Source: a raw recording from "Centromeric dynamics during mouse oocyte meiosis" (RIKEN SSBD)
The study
Confocal time-lapses of mouse oocytes in meiosis, concerned with SUMO, PIAS ligases, Sgo2 and PP2A at centromeres, and with centromeric cohesion.

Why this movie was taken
It is one of several recordings of oocytes expressing mNeonGreen-CENP-C, made in Sgo2-/- and Sgo2+/+ genotypes; this one is Sgo2-/-. Left panel: fluorescence, a maximum projection of 21 planes 1.2 µm apart. Green is mNeonGreen-CENP-C, which targets kinetochores; magenta is not named for this set and is probably H2B-mCherry (chromosomes). Right panel: transmitted light, middle plane only. Field 30 µm (0.068 µm per original pixel). 398 frames, about 1.81 min apart, 0 to 716.7 min; the meiotic stage at time 0 is not recorded and no drug or other treatment is mentioned. Projection hides depth, so spots that overlap may lie at different heights. Whole-field jumps are probably the microscope re-centring on the chromosomes. Images are smoothed (gamma 0.8), with one fixed contrast per channel for this movie; bleaching is uncorrected. Twelve frames are missing and appear black. The recording was not selected for what it shows and may be uneventful.

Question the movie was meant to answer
In an oocyte lacking Sgo2, how do the chromosomes and the CENP-C spots on them behave during meiosis, and when do any changes happen?

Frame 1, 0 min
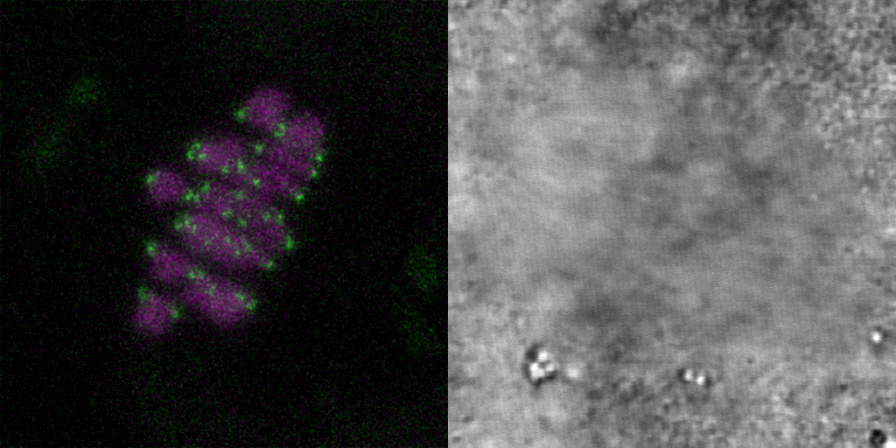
This is a mouse oocyte's meiotic chromosome set. In meiosis I, each bivalent is a pair of homologues joined by crossovers and by cohesin along the arms. The two sister kinetochores of each homologue normally act together, so homologues are pulled to opposite spindle poles. At anaphase I separase cuts arm cohesin, while Sgo2 is known to recruit PP2A to keep centromeric Rec8 uncleavable, holding sisters together until anaphase II. In other work, Sgo2 loss lets sisters come apart prematurely after anaphase I. This recording asks how chromosomes and kinetochores behave without it, and when.

The oocyte now appears to be in late prometaphase or metaphase I. The chromosomes, probably marked by H2B-mCherry, form a band about 17 µm long, and many are elongated across it with CENP-C at both ends, as expected of bivalents under tension from opposite poles. Several ends carry two or more close spots, probably paired sister kinetochores, though projection may merge neighbours. Arm cohesion therefore still holds homologues together, as expected, since Sgo2 is not needed for that. The central cytoplasm excludes granules, consistent with a spindle, and faint haze either side of the plate, in the mNeonGreen channel, may mark its poles.

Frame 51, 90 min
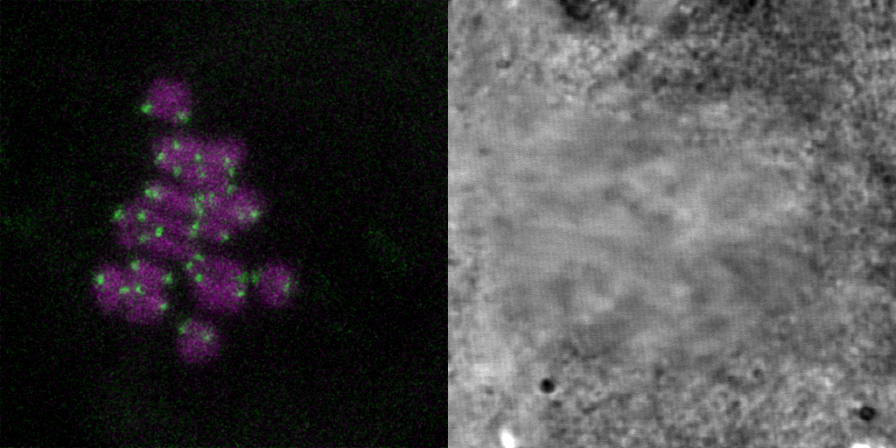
The oocyte stays in prometaphase or metaphase I for the whole 90 min: homologues remain joined and separase has shown no sign of acting. Separable bivalents still carry CENP-C at opposite ends, and no two chromosome sets move apart. The faint haze patches stay roughly 26 µm apart, so if they mark the poles, the spindle has not elongated. Their axis rocks by about 20° and ends only 10–15° from where it began. The chromosome band turns the same way, by up to 30°, so the spindle, or the whole oocyte, rotates a little while bivalents also redistribute within it.

The bivalents keep shifting within this spindle. Several sit off the main group at different times, and the set is now looser, with chromosomes lying on both sides of its midline. Kinetochores are probably still exchanging or adjusting microtubule attachments, which is normal in the long meiosis I of mouse oocytes. In other work, Sgo2 also recruits the microtubule depolymerase MCAK, tunes Aurora B/C and speeds bi-orientation (PMC3816256), so its loss could contribute to the loose alignment, but this recording alone cannot show that.

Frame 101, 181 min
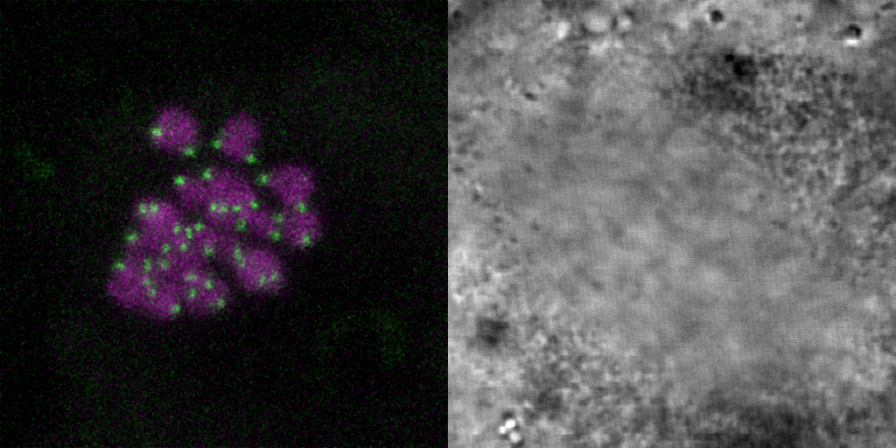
The oocyte is still in prometaphase or metaphase I at 181 min, and neither homologues nor sisters have visibly separated. The clearest cases are the two bivalents at one edge of the set, each carrying CENP-C at opposite ends along the line joining the two haze patches. Those patches remain about 26 µm apart, so if they mark poles, the spindle has still not elongated. Close pairs of CENP-C spots at one end are probably sister kinetochores lying side by side, though overlap in projection could also pair them.

The pole axis swings back by about 15°, undoing the previous drift, so the spindle or oocyte is rocking rather than rotating steadily. Meanwhile individual bivalents keep changing places, and the group shortens along its long dimension from about 18 to 14 µm and becomes nearly as wide as it is long. This is not clean congression: chromosomes still lie up to about 5 µm either side of the equator. Attachments are probably still being adjusted, but without a wild-type comparison the looseness cannot be assigned to Sgo2 loss.

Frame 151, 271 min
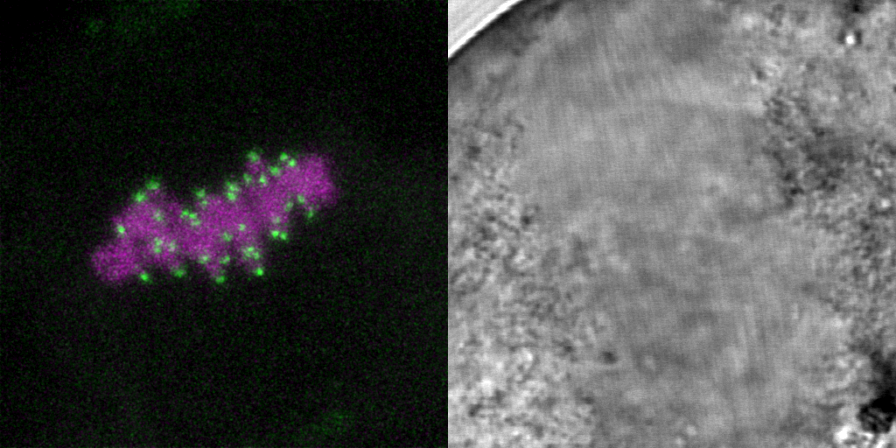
The oocyte has gone from loosely arranged bivalents to a compact metaphase I plate, so most kinetochores have probably reached bi-orientation. Bivalents are still scattered at 195–211 min, then draw together from about 226 min. By 271 min they form an edge-on plate with CENP-C spots lining both faces, many at the tips of chromatin drawn toward a pole, as expected of homologues under tension. One such arm already stands out from the forming plate at 244 min. Alignment can therefore succeed without Sgo2, so the earlier looseness was not a lasting failure. Homologues remain joined.

The axis between the haze patches turns by about 40° and the plate by about 25°, and the patches move from 26 to about 30 µm apart, mostly between 195 and 235 min, as the bivalents begin to gather. If they mark poles, the spindle has lengthened or tilted into the image plane; tilting would also make the plate look thinner. The oocyte's edge enters the field near one patch from about 211 min, consistent with spindle migration toward the cortex, which in other mouse oocytes precedes polar body extrusion, though re-centring makes this less certain.

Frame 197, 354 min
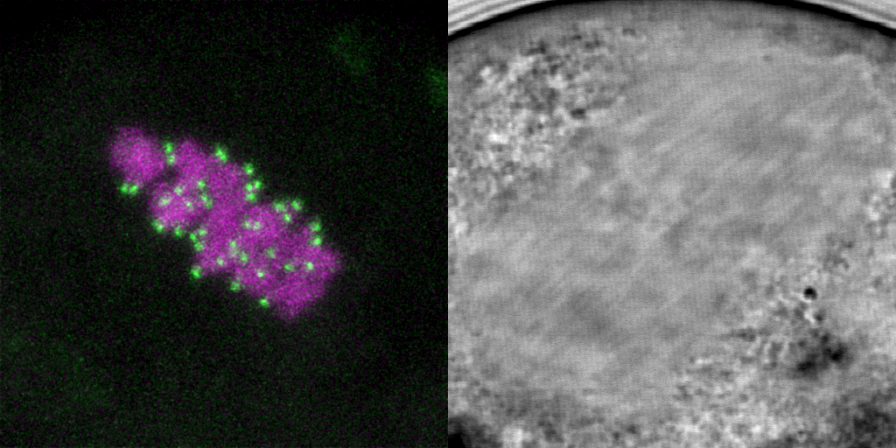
The oocyte holds metaphase I for another 83 min: homologues remain joined, with no sign yet that separase has cut arm cohesin. The bivalents are still mobile, however. Around 312-339 min gaps open between them, showing bars along the spindle axis with CENP-C near both ends and some displaced toward opposite poles, before they pack together again by 354 min. Part of this may be the spindle turning in depth, but kinetochore attachments are probably still being pulled unequally.

An outer bivalent now shows two close CENP-C spots, about 0.7 µm apart, at each pole-facing end, while its chromatin bulges away from the spindle. These are probably sister kinetochores pulled together toward one pole, so meiosis I co-orientation appears intact there without Sgo2.

The plate turns by roughly 55-60°, with the pole axis following, while the haze patches stay about 29 µm apart, so the spindle does not elongate. The nearby cortex turns the same way by about 40°, so much of this is probably the whole oocyte rolling, with a smaller turn of the spindle inside it. One presumed pole lies a few µm from the cortex, obliquely.

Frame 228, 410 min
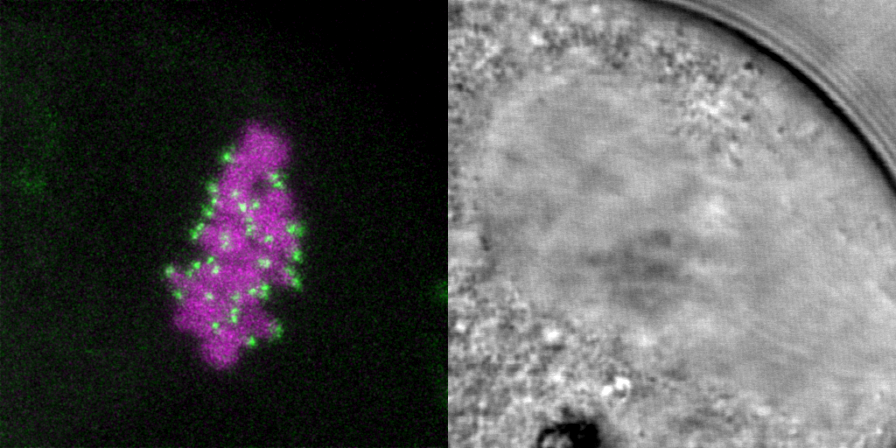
The oocyte remains in metaphase I, with homologues still joined and no visible sign that separase has acted. The plate loosens again: after a narrow phase at 372-383 min, bivalents spread along the spindle by 392-401 min, with gaps between them and CENP-C at chromatin tips drawn toward the poles, before some gaps close by 410 min. A rounded chromosome nearly detached at one end at 383 min rejoins the set by 392 min, so it is not a separation. This second loosening suggests that bivalents keep oscillating under opposing pulls, though spindle tilt could add to it.

The outer bivalent keeps close CENP-C pairs on both pole-facing sides at 401 min, probably still-associated sisters.

The plate and pole axis turn about 70°, while the cortex and surrounding granular cytoplasm turn the same way by roughly 45°. More than half of this is therefore probably the whole oocyte rolling, and the rest the spindle turning within it. The presumed poles stay just under 30 µm apart, giving no sign of anaphase elongation.

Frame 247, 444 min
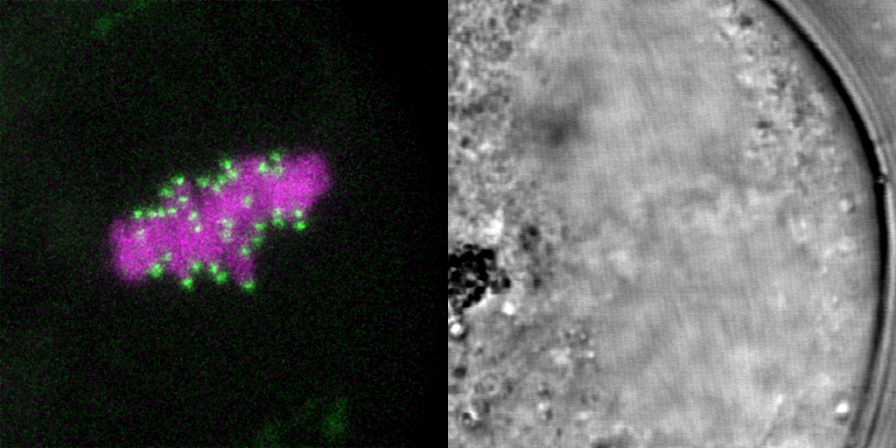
The oocyte is still in metaphase I, about 170 min after the plate first formed. Arm cohesin still appears to hold homologues together, and the presumed poles stay about 30 µm apart, so anaphase has not begun.

The bivalents line up again by 426–433 min: the plate narrows and CENP-C spots run along both faces, about 6–7 µm apart, with chromosome arms bulging free at the two ends. By 439 min gaps reopen, and one bivalent's kinetochore-bearing tip stretches toward a pole; a tip still projects there at 444 min. This third tightening and loosening fits bivalents oscillating under opposing pulls, though tilt could contribute. The projecting tip carries two close spots at 439 min, probably sisters still paired.

The plate turns about 50° and the pole axis about 40°, while the cortex and a dark cytoplasmic body turn roughly 40–45° the same way. The spindle therefore keeps nearly the same position relative to the cortex: almost all of this turn is probably the whole oocyte rolling. Without the start stage or a wild type, this duration cannot be called a delay.

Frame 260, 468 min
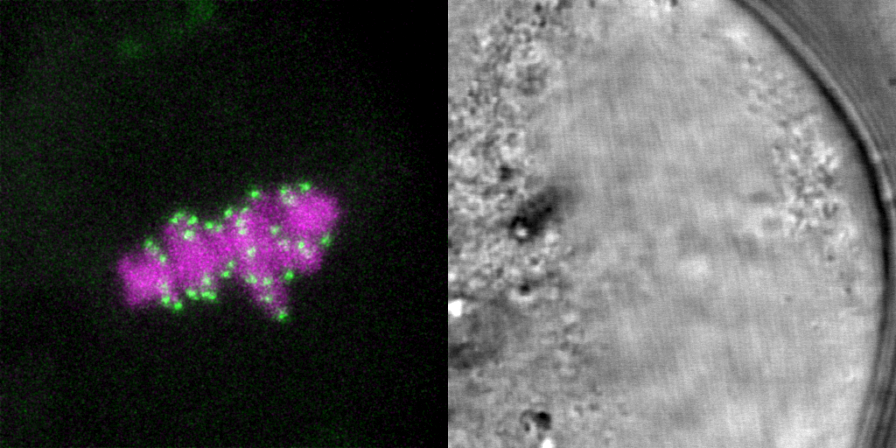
The oocyte is still in metaphase I, with homologues joined and no sign that separase has acted. The presumed poles remain about 29 µm apart until 464 min, after which one leaves the field, so the spindle has not begun anaphase elongation.

The bivalents' behaviour now differs from place to place. At 448 min the plate opens near its middle and two CENP-C-tipped chromatin arms reach toward the same pole. One is drawn back and the gap closes by about 455 min. The other stays out throughout, its reach fluctuating between roughly 3 and 4.5 µm, and it never breaks free. This bivalent is probably displaced or stretched poleward while still tethered to its partner, perhaps through unequal pulling or an unstable attachment. An unsatisfied checkpoint could then delay separase, but nothing here reports checkpoint activity. Its tip usually looks like one spot, so sister pairing cannot be judged.

The plate and cortex keep nearly the same orientation, so the rolling has largely paused. These movements therefore do not depend on it, though overlap in depth could still hide details.

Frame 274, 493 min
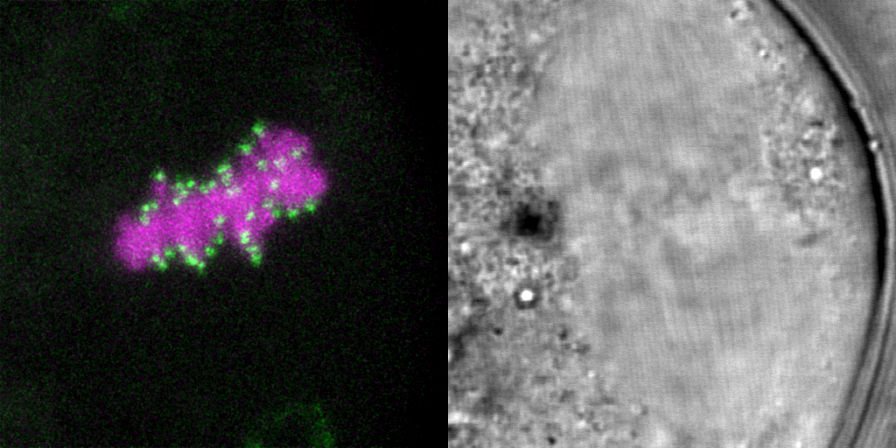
The oocyte stays in metaphase I for another 25 min, with homologues joined and no sign of separase action. The presumed pole that had left the field is visible again from 471 min, about 30 µm from its partner as before, so the spindle did not begin elongating while it was hidden.

The poleward-projecting bivalent is still tethered. Its arm becomes shorter and blunter around 477 min, with CENP-C spots about 1 µm apart at its end, then narrows and stretches again by 489 min. A row of several spots now lies along the arm: probably kinetochores of more than one bivalent superimposed in depth, although loosened sister kinetochores cannot be excluded.

Other bivalents loosen at 477 min, opening gaps, and pack together by 489 min, while another tip protrudes beside the arm at 484 min and one on the opposite face at 493 min. Unequal pulling is therefore not confined to one bivalent. Plate and cortex orientation barely change, so oocyte rolling is unlikely to explain this.

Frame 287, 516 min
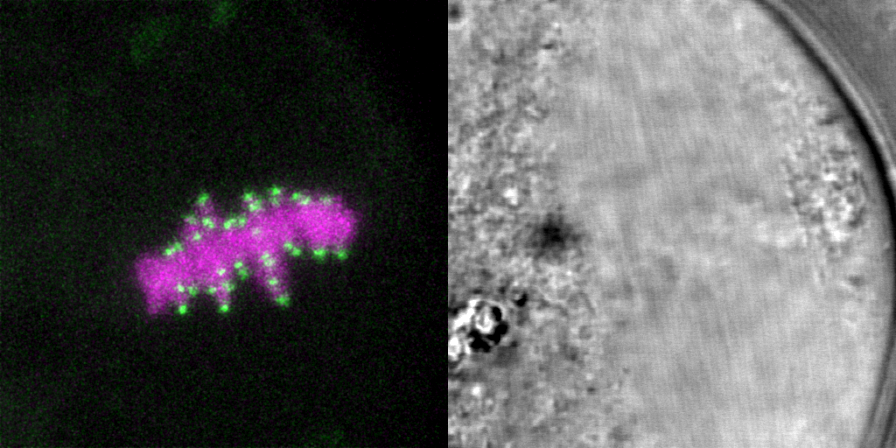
The oocyte is still in metaphase I. Its bivalents are pulled more unevenly, but homologues remain tethered and there is no sign of separase action. The presumed poles stay about 29–30 µm apart, so anaphase elongation has not begun.

The bivalents loosen at 500 min, opening gaps at one end of the plate, then pack into a bowed band with a smooth CENP-C row on one face at 505 min. The long-lived poleward arm stays out through this cycle, about 2–3 µm, so its pulling is partly independent of its neighbours. By 509 min another bivalent protrudes toward the opposite pole, and at 516 min several CENP-C-tipped arms project from both faces. In other Sgo2-deficient oocytes, loss of MCAK recruitment is linked to overstretched bivalents. That would fit, but cannot be tested without a wild type.

At 496–505 min the long arm ends in a single spot, with largely bare chromatin between it and spots at its base. This favours superimposed bivalents over loosened sisters for the earlier row of spots, although more spots line it again by 516 min.

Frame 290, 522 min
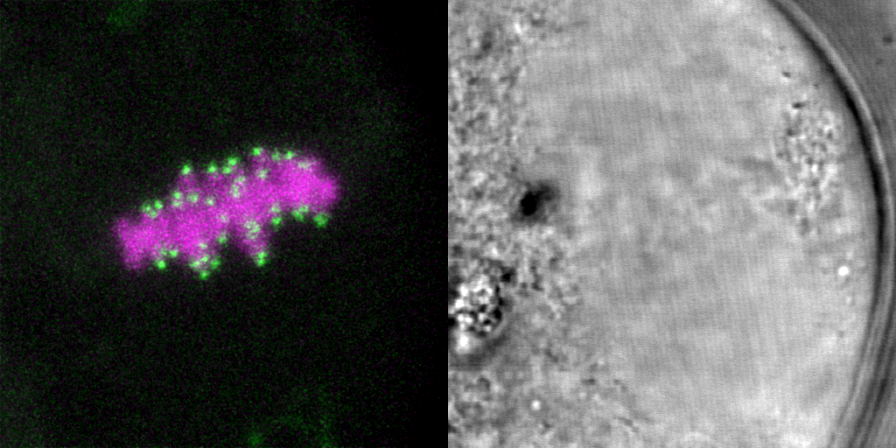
The oocyte remains in metaphase I, and several stretched bivalents are being drawn back toward the plate while homologues stay joined. The long-lived poleward arm shortens from roughly 4 to 2.5 µm and broadens. Two neighbouring arms on the same face still end in sharp single CENP-C spots at 518 min, but are blunter by 522 min, one beneath a cluster of several spots. On the opposite face, the most prominent tip also protrudes less. Recoil from both faces within about 4 min fits a transient drop in net poleward pull, with homologue cohesion drawing chromatin back, although tilt or overlap could contribute.

The long arm's tip resolves into two spots about 0.5 µm apart at 522 min, probably paired sister kinetochores; this is no wider than earlier pairs, so it does not indicate sister separation. The presumed poles stay near 30 µm apart, although one is now close to the field edge, so there is no evidence of anaphase elongation.

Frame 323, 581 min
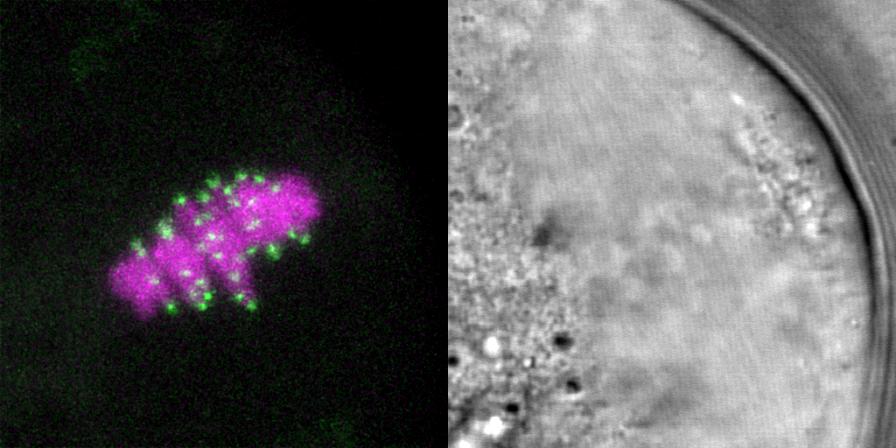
The oocyte remains in metaphase I for another hour, with homologues tethered and the presumed poles still about 30 µm apart, so separase shows no sign of having acted. The bivalents go through another cycle of displacement and realignment.

By 542 min the long-lived poleward arm has withdrawn, while CENP-C-tipped chromatin in the middle of the plate bulges toward the opposite pole. Some bivalents have probably shifted bodily across the equator as the balance of pull reversed, rather than only recoiling. By 552 min the bulge has gone and both faces are fairly even, so the former arm was not permanently stuck out of alignment. An arm projects from about the same place again at 561 min and reaches roughly 2.5–3 µm at 581 min, when gaps reopen between neighbours; it may be the same bivalent, but its identity is uncertain.

Its tip now shows two spots about 1 µm apart, too ambiguous in projection to call sister separation. Plate and pole axis turn only about 10°, too little to explain the reversal.

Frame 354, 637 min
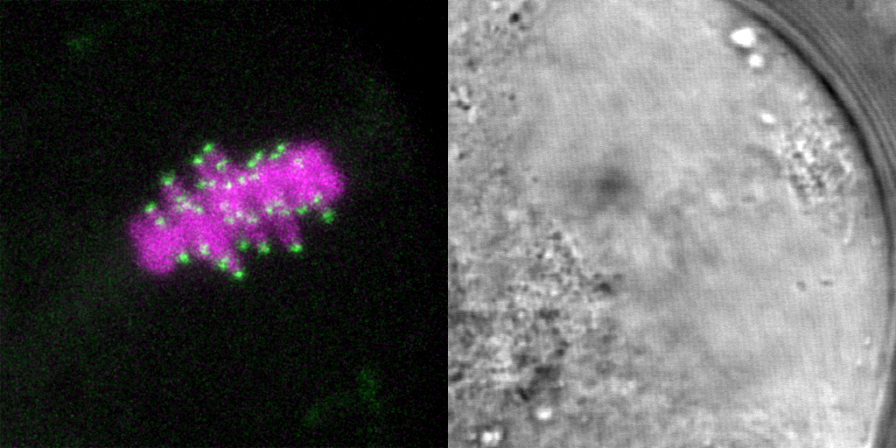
The oocyte remains in metaphase I, with homologues still tethered: the presumed poles stay about 30 µm apart, so there is still no sign that separase has acted. The bivalents instead go through another round of tightening and spreading.

By 590 min the poleward arm has shortened and both faces are fairly even. Two arms extend on that same face at 599 min, while kinetochores toward one end of the plate stay in tidy rows, so pulling is again uneven between bivalents. By 610 min another tip projects about 2 µm toward the opposite pole. At 619–628 min gaps reveal bars along the spindle axis, with CENP-C near both ends.

The span between the outermost CENP-C spots on opposite faces fluctuates: about 7 µm at 590 min, about 9 µm near 605 min, 7 µm at 626 min and 8 µm by 634 min. Bivalents are probably stretched and relaxed, displaced in opposite directions, or both; projection cannot distinguish these. Plate and pole axis turn only about 5°, so in-plane rotation does not explain the spreading, though tilt might contribute.

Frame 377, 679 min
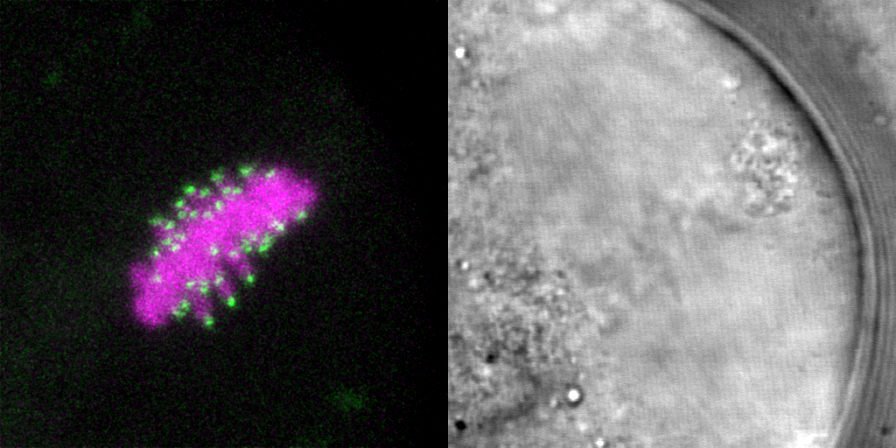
The oocyte remains in metaphase I, with homologues still tethered and no sign that separase has acted: the presumed poles stay about 29–30 µm apart. The spreading of the previous interval continues, then partly reverses. Gaps separate neighbouring bivalents at 652–664 min, and by 664 min several CENP-C-tipped arms reach 2–3 µm toward one pole while another projects oppositely.

By 679 min the opposite arm has withdrawn and the central gaps have closed, leaving that face fairly even, but three neighbouring arms still point toward the first pole. The overall kinetochore span shrinks from roughly 9 to 7.5–8 µm. Homologue cohesion probably draws chromatin back while pulling stays unequal locally. The arm tips mostly appear single, giving no clear evidence of sister separation.

The plate turns about 10–15°, but the pole axis only about 3–5°, leaving the plate closer to perpendicular. Bivalents have probably redistributed within the spindle, although tilt could contribute.

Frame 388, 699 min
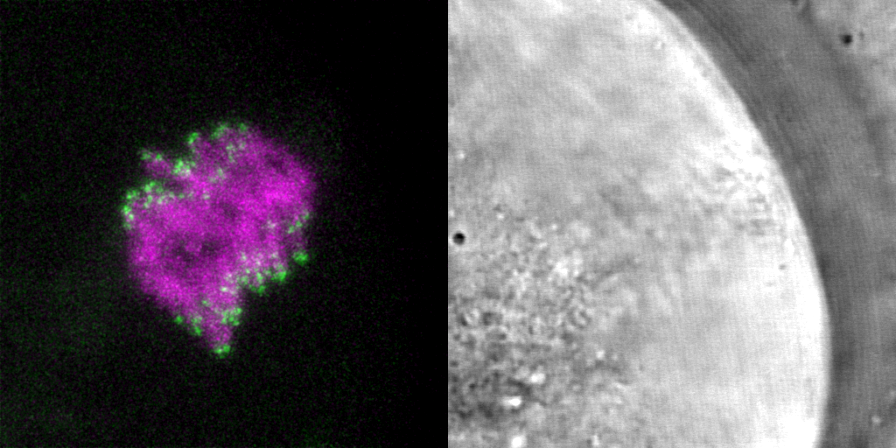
Anaphase I has probably begun between 695 and 699 min: separase now appears to be cutting arm cohesin, releasing homologues toward opposite poles. Until 695 min bivalents remained in metaphase, with both kinetochore rows becoming more even while a few CENP-C-tipped arms still projected. By 699 min the main rows have moved from about 6–7 to 10 µm apart, and chromatin between them has widened and thinned, with a dark centre. Both fronts shifting within about 4 min is unlike the earlier, uneven oscillations, although tilt could exaggerate the width.

Chromatin still joins the two fronts, probably as trailing or not yet resolved arms, so separation is incomplete. The resolved CENP-C spots rise from about 35, close to the 40 homologue centromeres of a mouse oocyte, to nearly 60, and each is about a quarter dimmer, often in pairs about 0.6 µm apart. Sister kinetochores that shared one spot are therefore probably coming apart as the arms do, as expected if centromeric cohesin is unprotected without Sgo2, although less overlap in projection adds to the count. Sisters still travel in common fronts.

The nearby cortex changes shape from 695 min, becoming angular and then flatter, probably through cortical remodelling as Cdk1 activity falls. No polar body bulge is visible yet.

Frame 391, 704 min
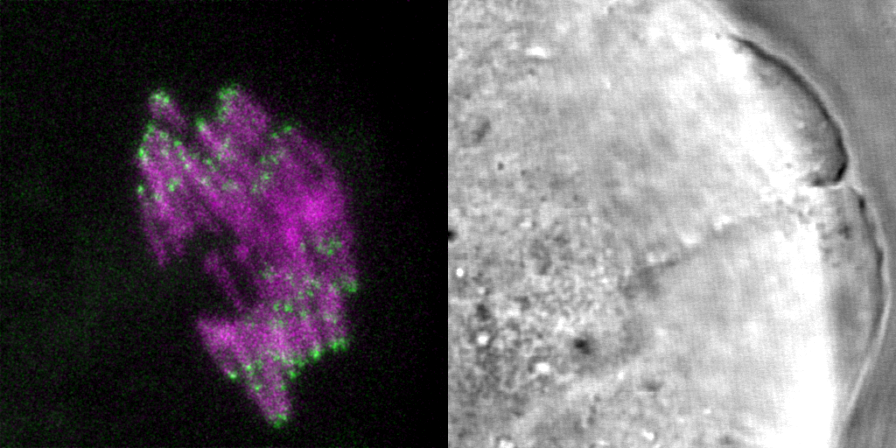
The oocyte is now clearly in anaphase I: homologues are moving to opposite poles, so arm cohesion has evidently been lost and separase has probably acted. The leading CENP-C fronts move from about 10 to 17 µm apart in 5 min, too far and too sustained for another oscillation. CENP-C leads and chromosome arms trail toward the equator, as expected when kinetochores pull them poleward.

Separation is uneven. On the side away from the cortex, a gap opens by 700 min and widens, crossed by thin chromatin strands, while nearer the cortex dense chromatin still joins the sets, through lagging arms or overlap in depth.

The cortex beside the spindle equator notches between 700 and 702 min and folds inward by 704 min, probably as actomyosin starts the cleavage furrow. A dark line running inward between the sets could be ingressing membrane or the central spindle.

Nearly 70 CENP-C spots are now resolved, about twice the metaphase number, and each is little more than half as bright. This fits most sister kinetochores having separated from one another, by roughly 0.7 µm, while still heading for the same pole. It is early evidence that sister centromeres are no longer held tightly without Sgo2, although spreading of the chromosomes also reveals spots that had overlapped.

